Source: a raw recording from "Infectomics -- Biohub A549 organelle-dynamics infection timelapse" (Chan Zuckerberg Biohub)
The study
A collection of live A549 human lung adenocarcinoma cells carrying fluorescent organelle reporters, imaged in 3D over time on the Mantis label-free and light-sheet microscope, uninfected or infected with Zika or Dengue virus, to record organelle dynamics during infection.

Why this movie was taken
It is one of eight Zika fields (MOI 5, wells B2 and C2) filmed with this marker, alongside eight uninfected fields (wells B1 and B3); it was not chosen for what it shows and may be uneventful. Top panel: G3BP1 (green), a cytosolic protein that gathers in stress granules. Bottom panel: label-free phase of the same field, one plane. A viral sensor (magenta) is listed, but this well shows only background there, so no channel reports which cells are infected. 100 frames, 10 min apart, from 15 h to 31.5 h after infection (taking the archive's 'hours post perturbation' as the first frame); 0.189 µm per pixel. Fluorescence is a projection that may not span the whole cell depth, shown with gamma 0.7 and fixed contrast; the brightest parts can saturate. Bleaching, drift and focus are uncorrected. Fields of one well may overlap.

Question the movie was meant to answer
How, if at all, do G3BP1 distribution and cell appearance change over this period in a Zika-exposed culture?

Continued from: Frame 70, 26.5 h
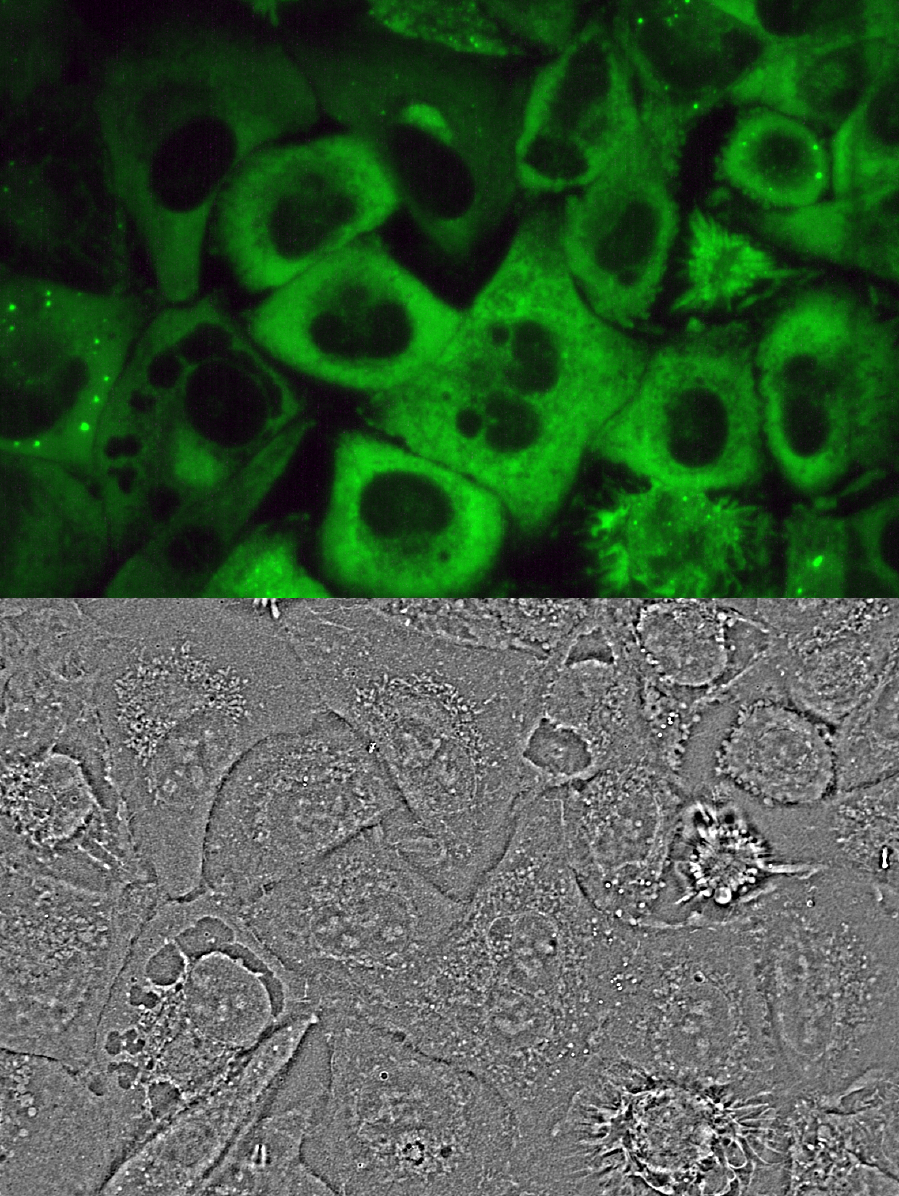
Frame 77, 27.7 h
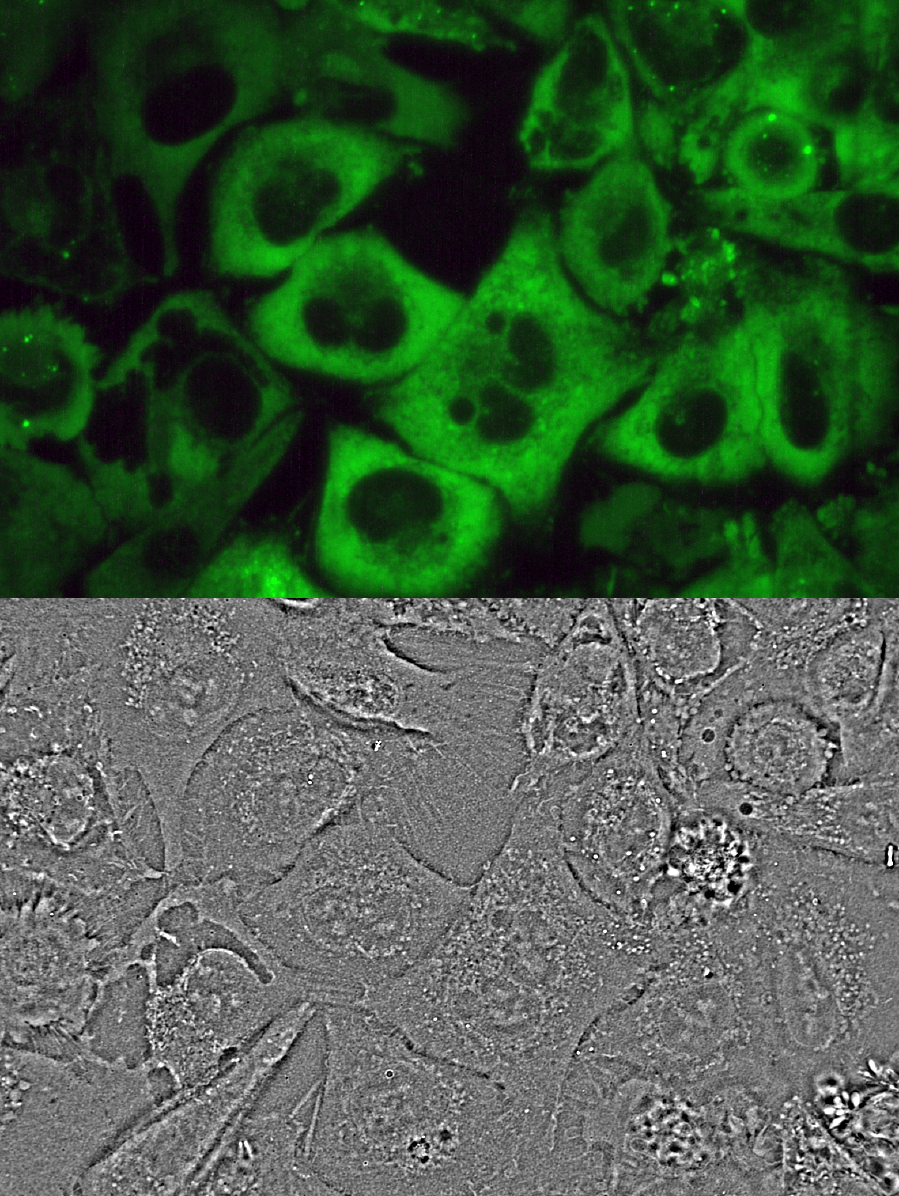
Cell death is now confirmed and spreading, and it takes two forms. The second binucleate cell keeps its spikes and G3BP1 puncta until 26.7 h, is lacy at 26.8 h, swells into smooth blebs by 27.0 h, and by 27.2–27.3 h is a dim remnant around a granular body. Such rapid loss of a cytosolic protein suggests membrane rupture, probably secondary necrosis or another lytic death. The triangular cell instead shrinks and breaks into compact G3BP1-rich fragments, fitting apoptosis.

The upper-middle cell keeps its juxtanuclear patch as its margin withdraws at 27.5 h; by 27.7 h it has collapsed sideways, leaving retraction fibres on bare substrate, and the patch is carried along beside the nucleus, dimmer but still visible. Such a body holds together better than the small puncta, which had already faded. The punctate left-edge cell pulls in by 27.7 h with granules intact. Both may be dying, though rounding alone does not prove it. In the left-of-centre cell, vacuoles merge into larger cavities.

The first binucleate cell and its bright neighbours stay spread and diffuse, so damage is selective, perhaps reflecting uneven infection.

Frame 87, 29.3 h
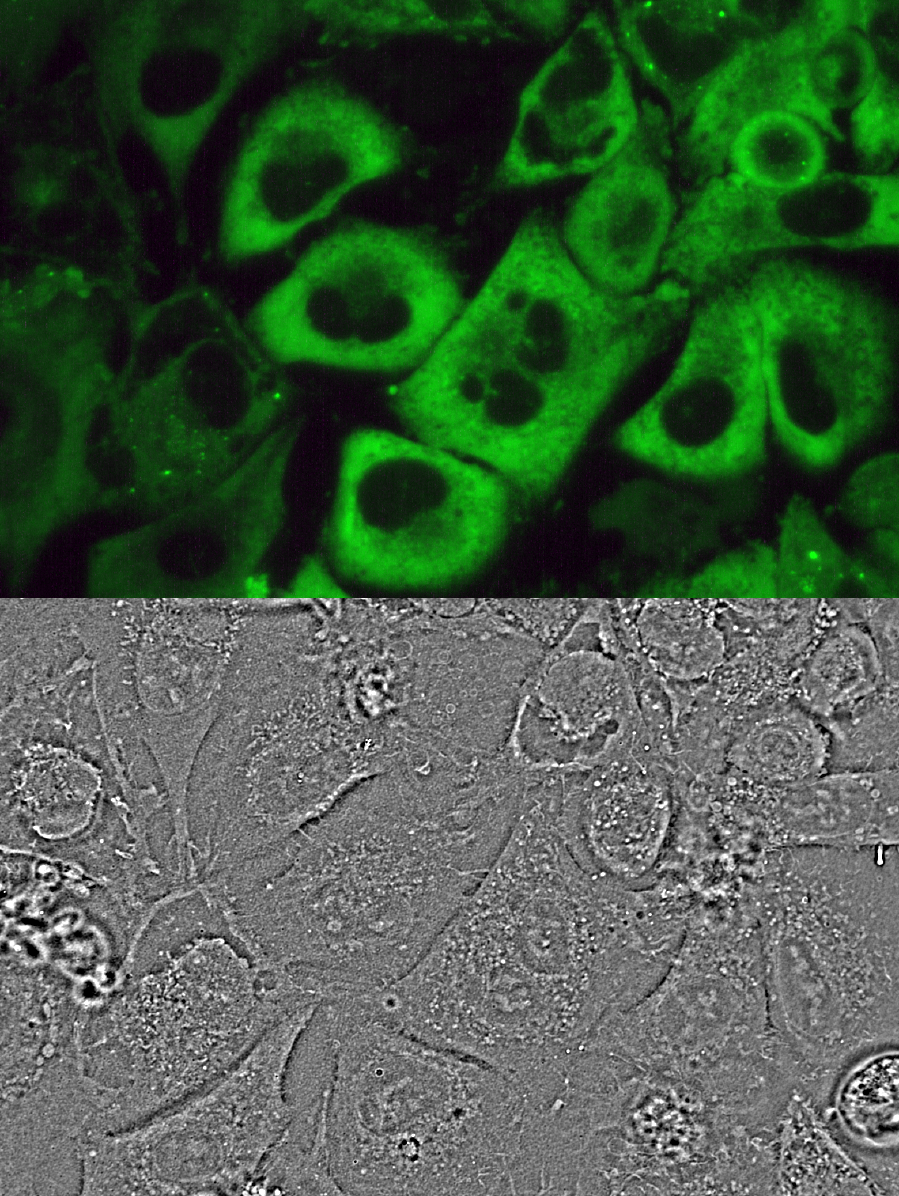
Death takes more cells, and the upper-middle collapse now looks lytic. That cell blebs by 28.0 h and has a smooth, dim G3BP1 bulge at 28.2 h; by 28.5 h the bulge is fading, leaving a compact phase remnant and suggesting membrane rupture. The left-edge cell, which carried puncta, becomes a cluster of blebs by 27.8–28.0 h, then fades to a remnant without visible granules, while a weakly expressing neighbour occupies the area. A cell at the lower-right corner blebs at 27.8 h and balloons into a smooth, faintly labelled sphere by 28.2 h, another probable lytic death. The triangular cell's G3BP1-rich fragments also fade.

The left-of-centre cell survives. At 28.3 h, within 10 min, its vacuoles lose contrast, G3BP1 enters the spaces they occupied, the surrounding cytosol dims, and fine puncta appear while the juxtanuclear patch breaks into grains; by 29.3 h these cluster where the patch lay. Vacuole loss and granule onset thus coincide here, as in the upper-right daughter at 22.3 h. Leaked vacuole fluid diluting the cytosol is one possible trigger.

The first binucleate cell and its bright neighbours remain diffuse and intact, so death is still selective, though infection remains unmarked.

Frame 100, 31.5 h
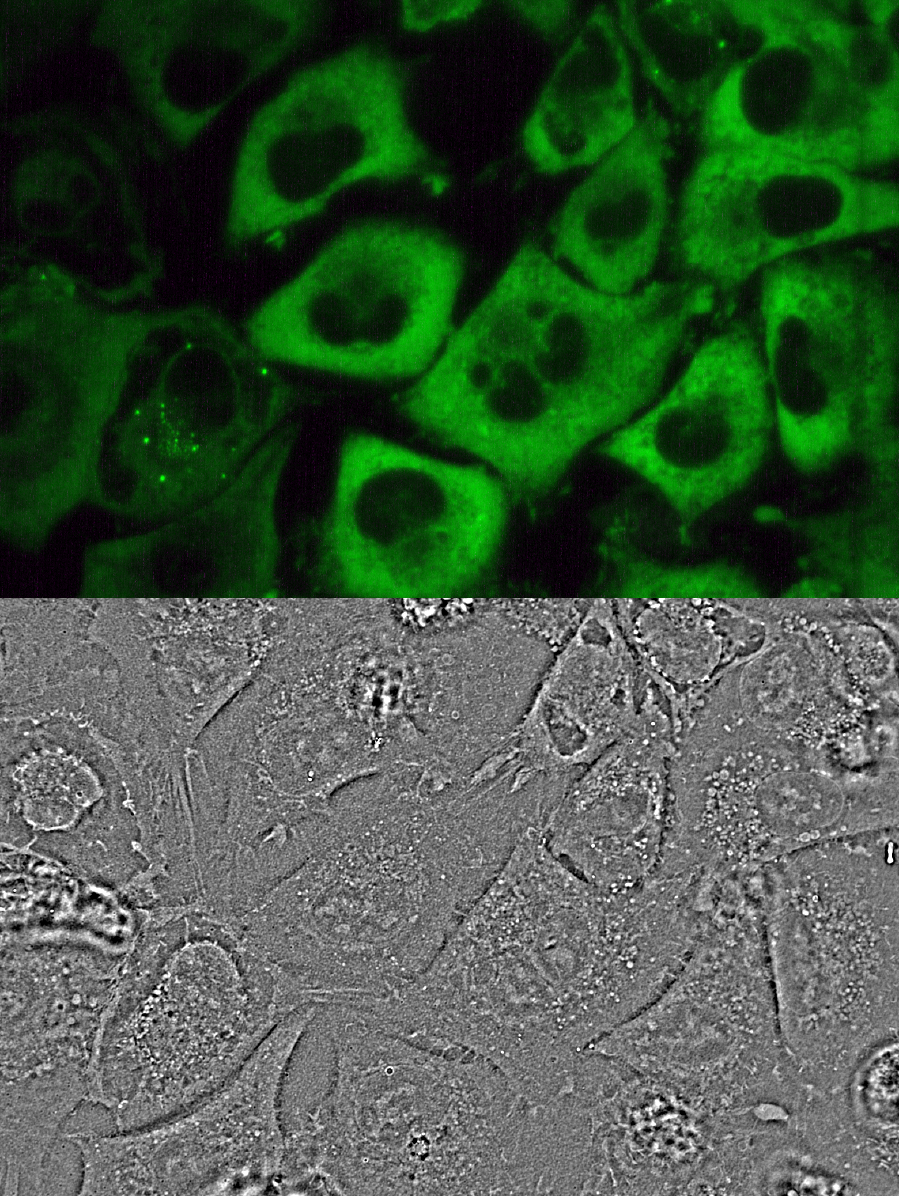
G3BP1 condensation persists in the left-of-centre survivor: its juxtanuclear puncta become brighter and more tightly clustered by 30.8 h and remain at 31.5 h, while the surrounding cytosol stays dim and cavities re-form around the nucleus from about 30 h. This fits G3BP1 moving into long-lived condensates, perhaps through sustained stress or association with viral membranes. The left-edge cell that has had perinuclear cavities since 15.2 h is also still attached, so vacuolation does not commit a cell to rapid death.

Cell loss continues. A rounded upper-right cell with peripheral G3BP1, the lower daughter of the 22.7 h division, shrinks and loses its ring by 30.0 h, leaving a granular phase body, which suggests lytic death. A broad neighbour with a G3BP1-free nucleus then occupies that area. The punctate lower-right cell keeps its granules until 31.0 h and collapses within 10 min, leaving dim fragments.

The two bright right-hand cells separate by 30.3 h, and one extends a process into the cleared space, so contacts are being remodelled without obvious rupture. The first binucleate cell and most bright neighbours still have diffuse G3BP1. Condensation and death were therefore uneven, and without an infection marker neither can be tied to infection in a given cell.

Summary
G3BP1 is dispersed while mRNAs are being translated, and in other work it condenses with mRNA when initiation stalls. From 15 to 18 h it stayed diffuse in a nearly closed, dividing A549 sheet, although one left-edge cell already had G3BP1-free vacuoles around its nucleus. Granules appeared in a weakly expressing cell by 18.0 h and its neighbour by 18.8 h, and had dissolved by 19.7 h. A second wave began at 21.8 h and recurred cell by cell. Compact juxtanuclear G3BP1 patches formed in several cells, and perinuclear vacuoles spread to others from 20.0 h.

Mitosis continued meanwhile: cells rounded at about 17.7, 20.0, 20.3 and 22.0 h, and most daughters re-spread. From about 26 h individual cells contracted, blebbed or lost G3BP1, probably through both apoptotic and lytic death, and gaps opened. By 31.5 h one survivor held clustered puncta in dim cytosol, while the first binucleate cell and most bright neighbours remained diffuse and spread. The response was strongly cell-specific.

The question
G3BP1 distribution changes in a minority of cells: diffuse at 17.0 h, punctate at 19.0 h, cleared by 19.7 h, then punctate or patched from 21.8 h to the end. Appearance changes through vacuolation (15.2 h in one cell, others from 20.0 h), then collapse and loss between 26.2 and 31.2 h. Several dying cells had carried puncta, but the triangular cell showed none clearly, so granules neither prove nor always precede death. Three uninfected fields from well B1, sampled over the same hours, kept diffuse G3BP1, showed no comparable vacuoles or granule waves and little death, whereas a second field of this well and one of Zika well C2 showed all three. The combination therefore goes with Zika exposure, but the uninfected fields come from one well, brief episodes between sampled frames could be missed, and no channel marks infection, so no single cell's change can be assigned to the virus. Total G3BP1 cannot be judged, because bleaching, focus and layer shifts are uncorrected.

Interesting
1. Vacuoles and granules are linked in time. In two cells, at 22.3 and 28.3 h, puncta appeared within about 10–20 min of the vacuoles losing their outlines; a left-edge cell at 23.7 h probably did the same. ER swelling is reported in Zika infection (PMC6971992), and collapse could dilute or stress the cytosol. The timing is fairly secure, the cause is not. An ER-lumen marker and an osmotic challenge of uninfected cells would test it.

2. Granules arose mainly in weak expressers, in at least two waves, with juxtanuclear patches in cells that had puncta. Stress granules cycling through PKR and GADD34 would explain the dissolution by 19.7 h; RNase L-dependent bodies, which form in A549 cells without eIF2α phosphorylation (PMC7008361), are an alternative for the small puncta, and replication sites or aggregates for the patches. Confidence is moderate, since puncta are easier to see against dim cytosol. PKR and RNase L knockouts, and staining for dsRNA, TIA1 and p62, would separate these.

3. Two neighbouring pairs became binucleate, by 16.3 and 22.7 h. The second probably reflects furrow regression after a division seen here; the first could also be cell fusion. Uninfected fields also contain binucleate cells, some from the start, so the state needs no infection. DNA and midbody markers would establish the route, and counts across matched wells would show whether the rate changes.

